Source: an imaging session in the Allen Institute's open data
# A motionless picture sets the visual cortex beating

A mouse sits still in front of stripes that do not move. One might expect its visual cortex to respond briefly and then settle. In this animal it did something else. Many neurons tuned to the stripes built up their activity over seconds and held it for as long as the stripes stayed. About ten times a minute that steady activity collapsed, and the whole imaged column pulsed together at 3.6 beats per second. A second or so later the steady activity returned.

The rhythm almost never appeared on a blank screen. It lowered the activity of most cells and nearly halved the signal for the picture. Yet a change of picture arriving in the middle of it still drove the cortex, and the mouse reported the change as quickly as ever.

## The circuit and the experiment

The primary visual cortex receives the eye's signals through the thalamus. Its neurons prefer edges of particular orientations, and many also care exactly where the light and dark bars fall. Excitatory cells with similar preferences tend to connect to each other, inhibitory cells restrain them, and the cortex projects back to the thalamus, closing a loop.

This Allen Institute session followed 3,264 neurons in a head-fixed, five-month-old female mouse. They lay in eight planes, 37 to 304 micrometres deep, in a column 400 micrometres wide. A fast calcium indicator, jGCaMP8s, was concentrated in the cell bodies of excitatory and inhibitory neurons alike, so the two kinds cannot be told apart. Each cell was sampled 10.7 times a second. "Activity" below means the percentage rise of a cell's fluorescence over its baseline.

The mouse was at an early stage of training on a change-detection task. For an hour a static grating filled the screen with no blank intervals. Every so often, typically after 8.5 seconds and at most after 53, it switched between vertical and horizontal, and a prompt lick earned water (20 changes brought it free). There were four gratings, because each orientation had a "twin" turned through 180 degrees, which keeps the orientation but can displace the bars. Five minutes of grey screen preceded and followed the task, and a short film closed the session.

For 21 minutes the mouse worked. It reported 73 of 78 changes and licked at only 2 of 14 sham changes, although premature licks cut short two-thirds of its trials. Then it largely quit, reporting 12 of the remaining 228. It seldom ran during the task.

## 1. The rhythm comes with the gratings and favours a resting animal

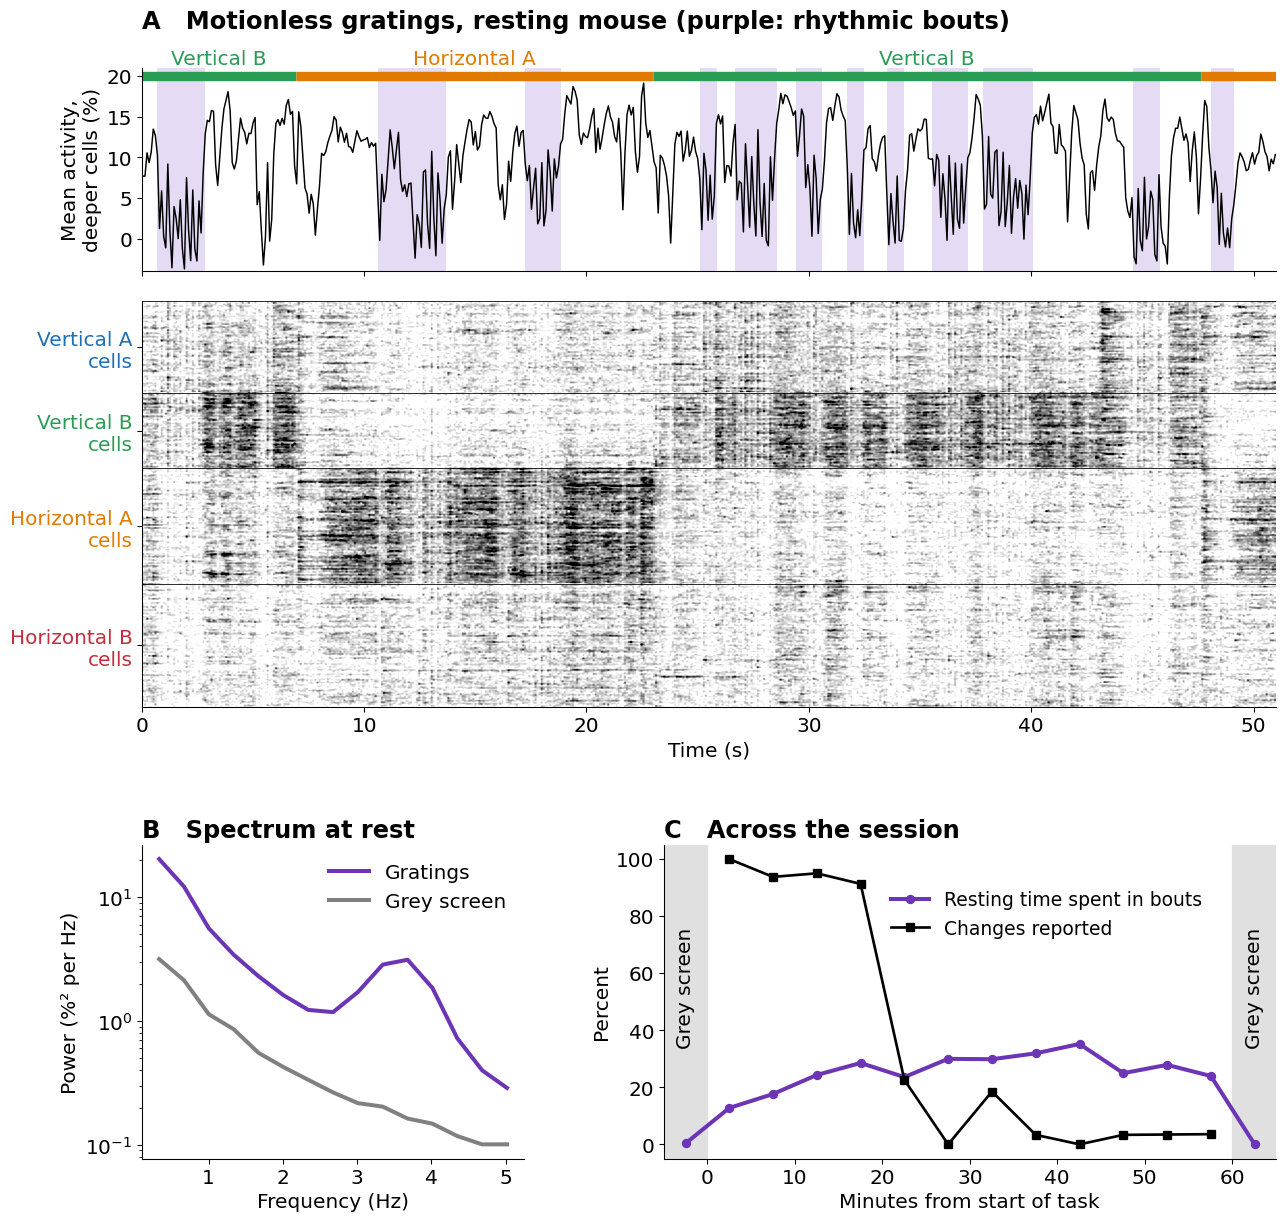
Panel A shows 51 seconds in which the mouse did not turn its wheel or lick. The cortex alternates between a high plateau and runs of sharp dips. Counting three or more regularly spaced dips as a bout, the hour of gratings held 576 bouts. The median bout lasted 1.1 seconds and four cycles, and the longest lasted 4.2 seconds. Ten minutes of grey screen held one.

Bouts filled 28% of resting time under gratings (23% to 39% with stricter or looser definitions), against 0.2% on grey. Mean activity at rest was similar in the two conditions, 6.6% and 5.9%. All fluctuations were larger under gratings, but only there did the spectrum have a peak, standing four times above neighbouring frequencies (panel B). No bout occurred during the 40 seconds that the mouse spent running in front of gratings, or during the film, through most of which it ran.

The particular picture mattered. Bouts took up 32% to 39% of resting time under the vertical gratings and 18% to 21% under the horizontal ones. They were more than an echo of the change, since 72% began over three seconds after it.

The column beat as one. All eight depths peaked within about 25 milliseconds of each other. The amplitude grew from 1.3% in the top plane to 6.0% at 266 micrometres, partly because deeper cells were more active to begin with, then fell to 4% in the deepest.

Heartbeat or brain movement could fake a rhythm, but neither fits. The planes were sampled at staggered moments, and their timing matches a true 3.6 Hz wave and excludes a faster one disguised by slow sampling. Movement should brighten some cells and dim others, whereas 99% rose and fell together. And a tuned cell lost twice as much fluorescence in a bout when its preferred grating was showing, while the tissue around it lost the same amount either way.

Electrical recordings have described a 3–5 Hz, alpha-like rhythm in mouse visual cortex. It can arise spontaneously or be evoked by visual stimuli (Einstein and colleagues, 2017) and has been tied to the loop with the thalamus (Nestvogel and McCormick, 2022). This is probably the same rhythm, seen in thousands of cells at once. A plausible mechanism is that sustained visual drive loads the loop with inhibition, until it tips into cycles of silence and rebound. The thalamus was not recorded, however, and a related 5 Hz rhythm that appears with familiar stimuli can be reproduced by a model in which the cortex itself oscillates (Gao, Lim and Chubykin, 2021).

## 2. Fast cells announce the change and slow cells join seconds later

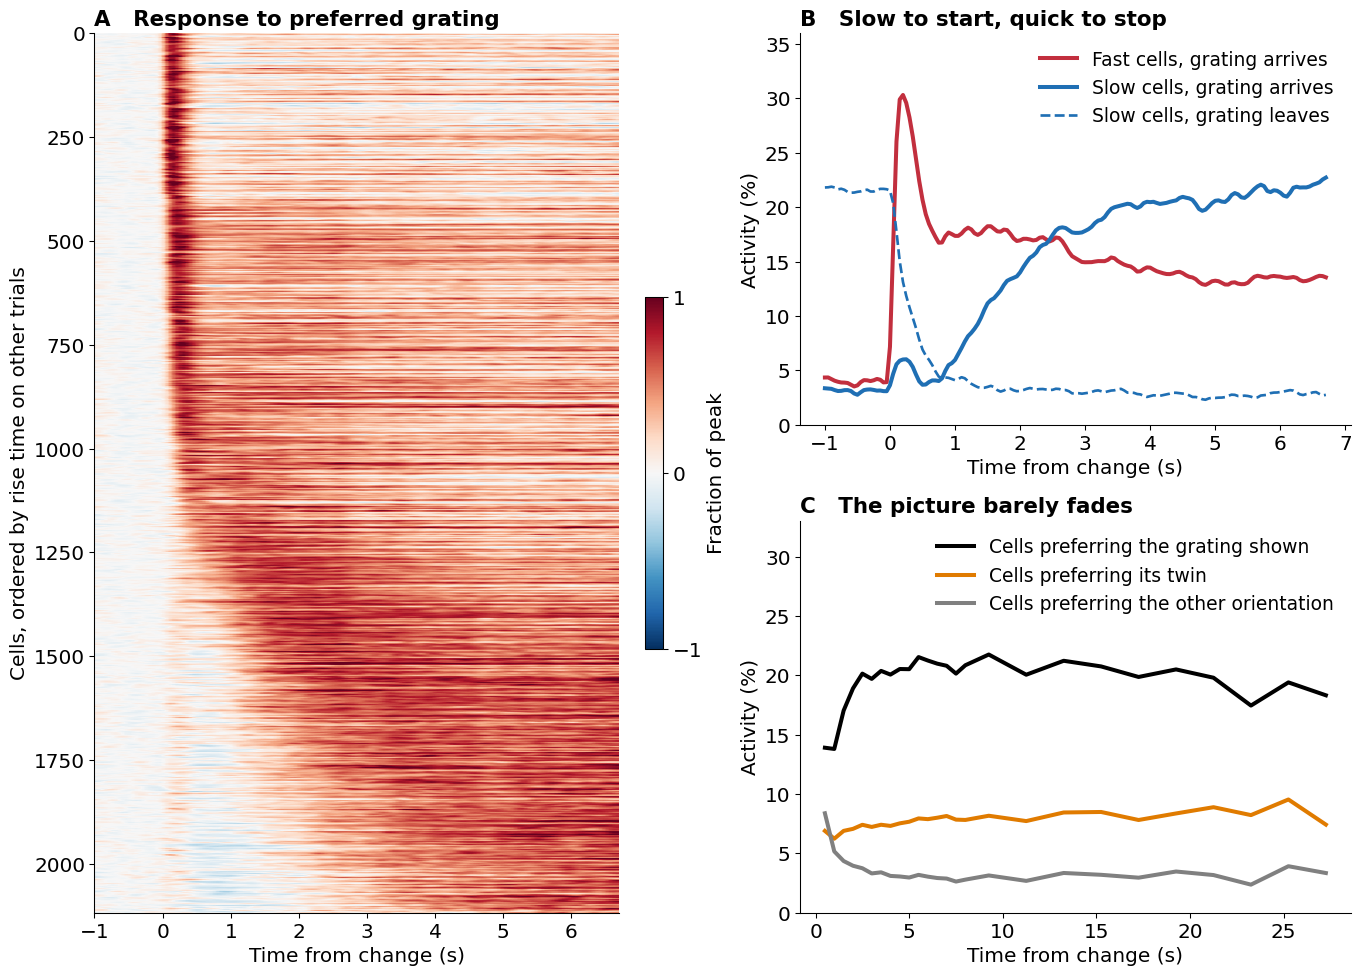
Of 2,117 cells with a clear response, 51% reached half their peak within 0.3 seconds of their preferred grating's arrival. Another 38% took more than a second, and 20% of the total took more than two. Relatively few lay between. Each cell kept its place in this order, with a rank correlation of 0.87 between separate sets of trials (panel A).

The fast group was halfway up about 70 milliseconds after the screen changed, and later sank to roughly 40% of its peak. The slow group gave a small blip, stayed nearly quiet until about 0.8 seconds, and reached half its final level at 1.7 seconds (panel B). The working mouse typically licked at 0.38 seconds, so the slow cells' main response came too late to inform that decision. Slow cells made up 49% of responders in the upper three planes and 33% below 180 micrometres.

A sluggish indicator cannot be the whole explanation, because the same cells fell halfway in 0.25 seconds when their grating left. Calcium accumulation probably does stretch the rise: for estimated spiking, the half-time shortens to about one second. Licking, reward and the rhythm were not needed either. On ignored changes with no wheel movement and no early bout, the half-time was still 1.75 seconds. On rewarded changes it was shorter, 1.25 seconds.

Slow cells could nevertheless be quick. The session's first grating followed grey, and the slow group that preferred it jumped at once, averaging 20 percentage points over baseline before 0.8 seconds. On its 89 later appearances, always after another grating, that early rise averaged almost zero and reached at most 13. This single trial suggests that the delay is an after-effect of the preceding grating, perhaps lingering adaptation or inhibition.

## 3. The cortex holds a still picture with little fading

Several seconds after a change, 87% of cells distinguished among the four gratings more than chance allows, many of them weakly. A third, 1,068 cells, were strongly tuned, meaning that the grating explained over a fifth of their variation from one presentation to the next. Their share rose from 14% in the top two planes to 49% in the deepest two. They formed four intermingled groups, one per grating. Cells within 50 micrometres shared a preference about as often as distant cells, 26% of the time.

These groups barely tired (panel C). Their selective signal is the activity of cells preferring the displayed grating, minus that of cells preferring the other orientation. In the 26 presentations that lasted beyond 20 seconds, it was still 85% of its level at five to seven seconds. Once a grating had been up for three seconds, a single tenth-of-a-second snapshot of the population identified it correctly on 95% of occasions in held-out presentations. Virtually every error confused a grating with its twin.

Most strongly tuned cells, 80%, told the twins apart. Measured above its activity under the other orientation, a typical horizontal-preferring cell gave the twin only 6% of its best response, whereas a vertical-preferring cell gave it 53%. The sustained activity evidently records where the bars lie, as expected if it is continuously fed from the retina. The vertical twins may simply have been displaced less, or sideways eye movements may have blurred their difference. Neither the displacement nor eye position was available.

## 4. A bout dims the picture and recruits a small minority

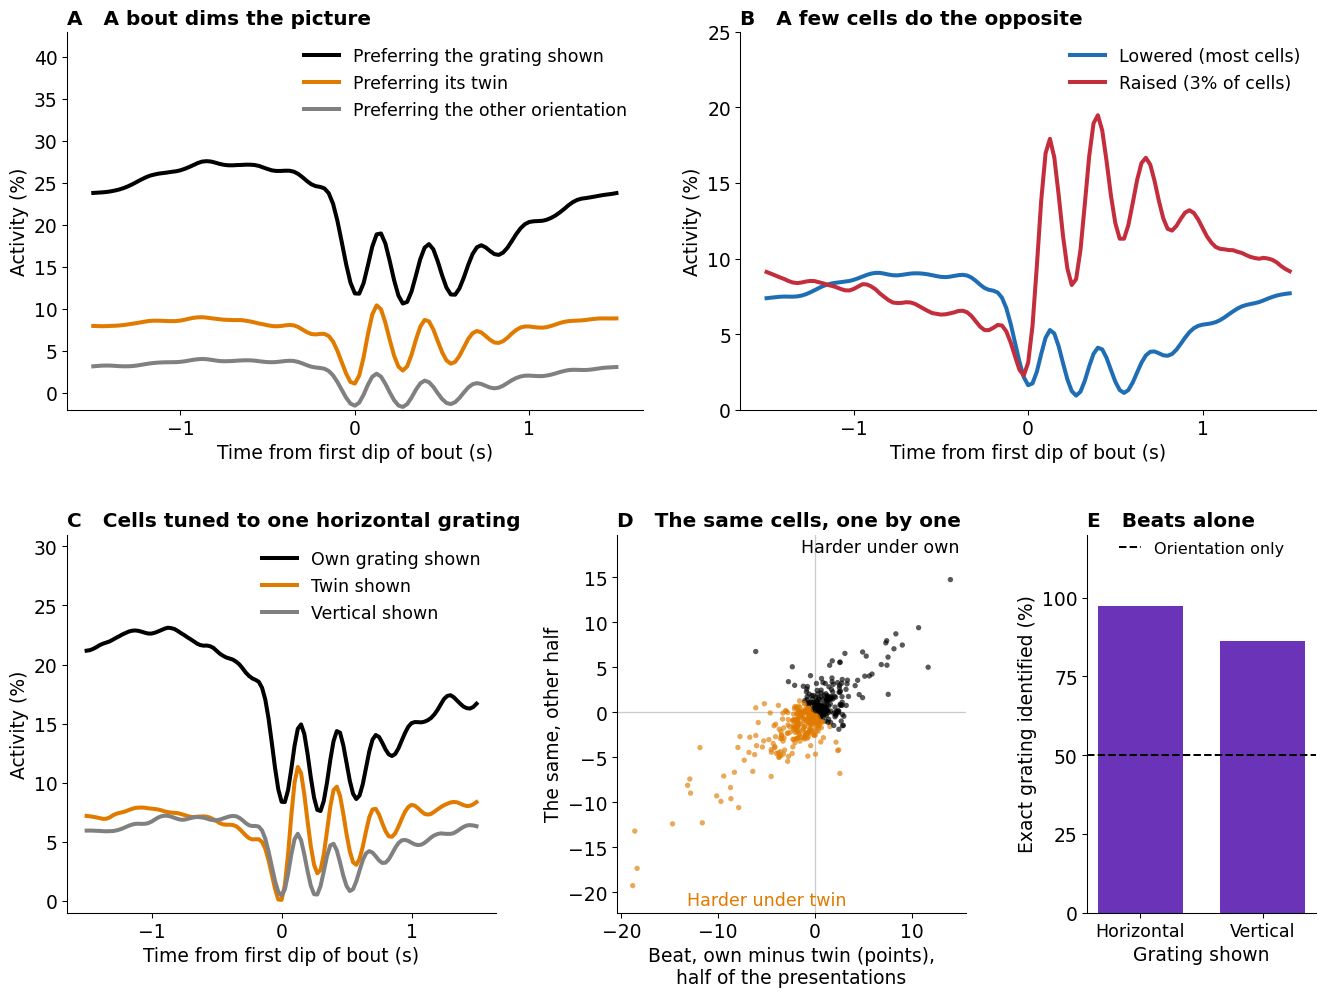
At the start of a bout, activity collapsed within about 0.2 seconds. Compared with steady, dip-free stretches of the same presentation, the selective signal fell by 43% (95% interval, 41% to 45%), and it was lower in 94% of 193 presentations (panel A). Activity fell in 84% of all cells, or 75% with a harsher allowance for stray light from surrounding tissue.

The picture survived the dimming. Snapshots taken within bouts identified the grating 94.5% of the time, against 95.2% in steady stretches. Lingering calcium may carry some of that information across the dips, so this does not show that spikes carry it at every instant.

Against the trend, 110 cells, 3.4% of the population, became more active during bouts (panel B). They dipped with the rest and then overshot on each beat. These cells favoured sudden events: their response to their best change of grating averaged 33%, three times that of other cells. Perhaps each rebound from silence reaches them as a fresh onset. Their activity sagged in the second before a bout, but only to its usual level in steady stretches.

## 5. The beats recruit cells that the still picture leaves quiet

If the rhythm simply chopped the ongoing response, a cell would beat hardest under its own grating and weakly under any grating that fails to drive it.

Panel C above follows some 450 cells whose response to a change clearly favoured one horizontal grating over its twin. Between bouts their activity was 21.5% under their own grating, 7.0% under the twin and 7.5% under vertical stripes. The twin was no better than the wrong orientation.

Within bouts that ranking changed. The average beat amplitude was 4.6% under their own grating, 4.9% under the twin and 3.3% under vertical stripes. A grating that gave this group no extra steady activity made it beat as hard as its favourite did, and 1.5 times as hard as the wrong orientation (95% interval, 1.4 to 1.6). The 124 equivalent vertical cells also beat about equally under both twins. The pattern survived the harsher allowance for stray light.

The equal averages hide opposite preferences. Among the horizontal cells, 8% beat reliably harder under their own grating and 16% under the twin, and the differences repeated across separate presentations with a correlation of 0.8 (panel D). Horizontal cells chosen instead for their strong sustained tuning still favoured their own grating, with beats of 4.8% against 3.9% under the twin and 2.0% under vertical stripes. Across the population, the beats alone identified the exact grating in 97% of horizontal and 86% of vertical presentations, where orientation alone would give 50% (panel E). The beats therefore keep both orientation and bar position, but a cell's favourite twin can differ between plateau and beat.

One possible mechanism is rebound. In the classic push-pull account of visual cortex, a cell excited by bars in one position is inhibited when light and dark swap. Under the twin, these cells or their thalamic inputs would be actively held down, and so primed to fire when inhibition lets go. Alternatively, each volley may spread through connections between cells of like orientation. A rhythmic tremor of the eyes cannot be excluded, though it would not readily explain the overall fall in activity.

## 6. The rhythm neither blinds the mouse nor marks the moment it quit

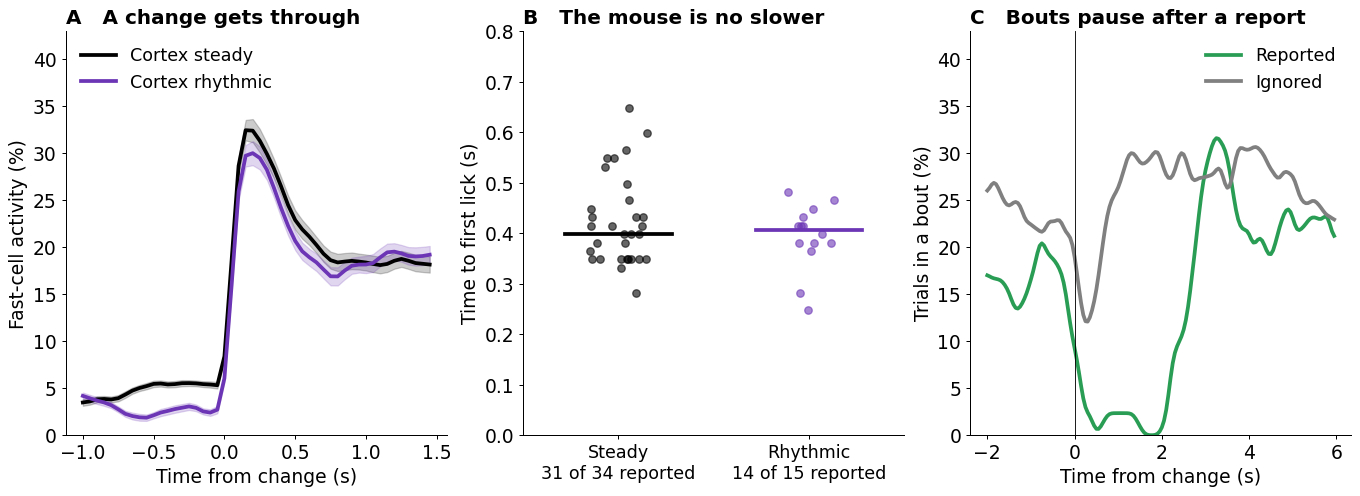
Earlier work found that this kind of rhythm reduces visual responsiveness (Einstein and colleagues, 2017). Here that held for the standing picture but not for a new one. Fast cells rose by 26 percentage points whether the change arrived during rhythmic dips (99 changes) or steady activity (117 changes). They started from a lower level in the rhythm and peaked slightly lower, a difference within chance (panel A).

While it was working, the mouse reported 14 of 15 changes that arrived during the rhythm and 31 of 34 that arrived in steady activity. Median reaction times were 0.41 and 0.40 seconds (panel B). Three further licks in the rhythm came too early to be reactions and are left out. The samples are small and the change is a large one, so a cost for faint stimuli remains possible.

A change did interrupt the rhythm (panel C). After ignored changes, the chance of being in a bout fell from 24% to 13% and recovered within a second. After reported changes it stayed near 1% for two seconds, while the mouse moved and drank, then returned to 31% by about three seconds. A strong visual volley probably breaks the cycle, and the arousal that accompanies movement may keep it from restarting.

Total time in bouts doubled after the mouse quit, from 12% to 24%, in part because it rested more. But at rest, bouts had already grown from 13% of the time in the first five minutes to 27% in minutes 10 to 21, when the mouse was still reporting most changes. After it quit, the figure was 28% to 29% (first figure, panel C). Nor did the cortex stop seeing. Fast cells responded to 220 of the 221 ignored changes, at 85% of the strength seen on reported ones, and the grating could be read out equally well before and after quitting. The failure to lick most likely arose beyond this cortex, perhaps from satiety.

## 7. A blank screen releases other cells and leaves only a trace of the groups

Ninety-one cells, 2.8% of the population, were less active under all four gratings than on the grey screen, both before and after the task. Their activity averaged 12% on the first grey screen, stayed near 4% through the hour of gratings and rose to 15% when grey returned. Both switches were too abrupt for slow drift. Of the cells found to be suppressed at the start of the task, 78% were lower under gratings at its end too, compared with 31% of other cells.

Inhibitory neurons containing the peptide VIP are suppressed by high-contrast gratings (Millman and colleagues, 2020) and are concentrated in the upper layers. About 60% of the suppressed cells lay in the upper four planes, which held 43% of all cells, with a second cluster in the deepest plane. Some may be VIP cells, and others may simply be held down by the inhibition that a large pattern recruits.

The four grating groups, meanwhile, nearly dissolved on grey. None reached its usual selective signal. Cells of the same group did fluctuate together a little more than cells of opposite orientation, with correlations of 0.042 against 0.036 before the task and 0.025 against 0.019 after it. The excess is small but well beyond chance, and it did not extend to twin groups. It fits weak, standing connections or shared inputs among cells that like the same bars in the same place. An hour of exposure did not enlarge it.

## What this session adds

In this cortex an unchanging scene was represented in two alternating ways. One was a plateau that specified the exact pattern. The other was a weaker, pulsed version that still specified it, partly through different cells. Sensitivity to a large change survived in both. An appealing guess is that the rhythm lets the cortex spend fewer spikes on old news while staying ready for something new.

All of this comes from one column in one mouse on one day. Grey appeared only outside the task and pupil size was not available, so arousal could contribute to the contrast between gratings and grey. Whether the rhythm reflects familiarity with these gratings, or would appear under any sustained high-contrast pattern, is a question that one session cannot answer.

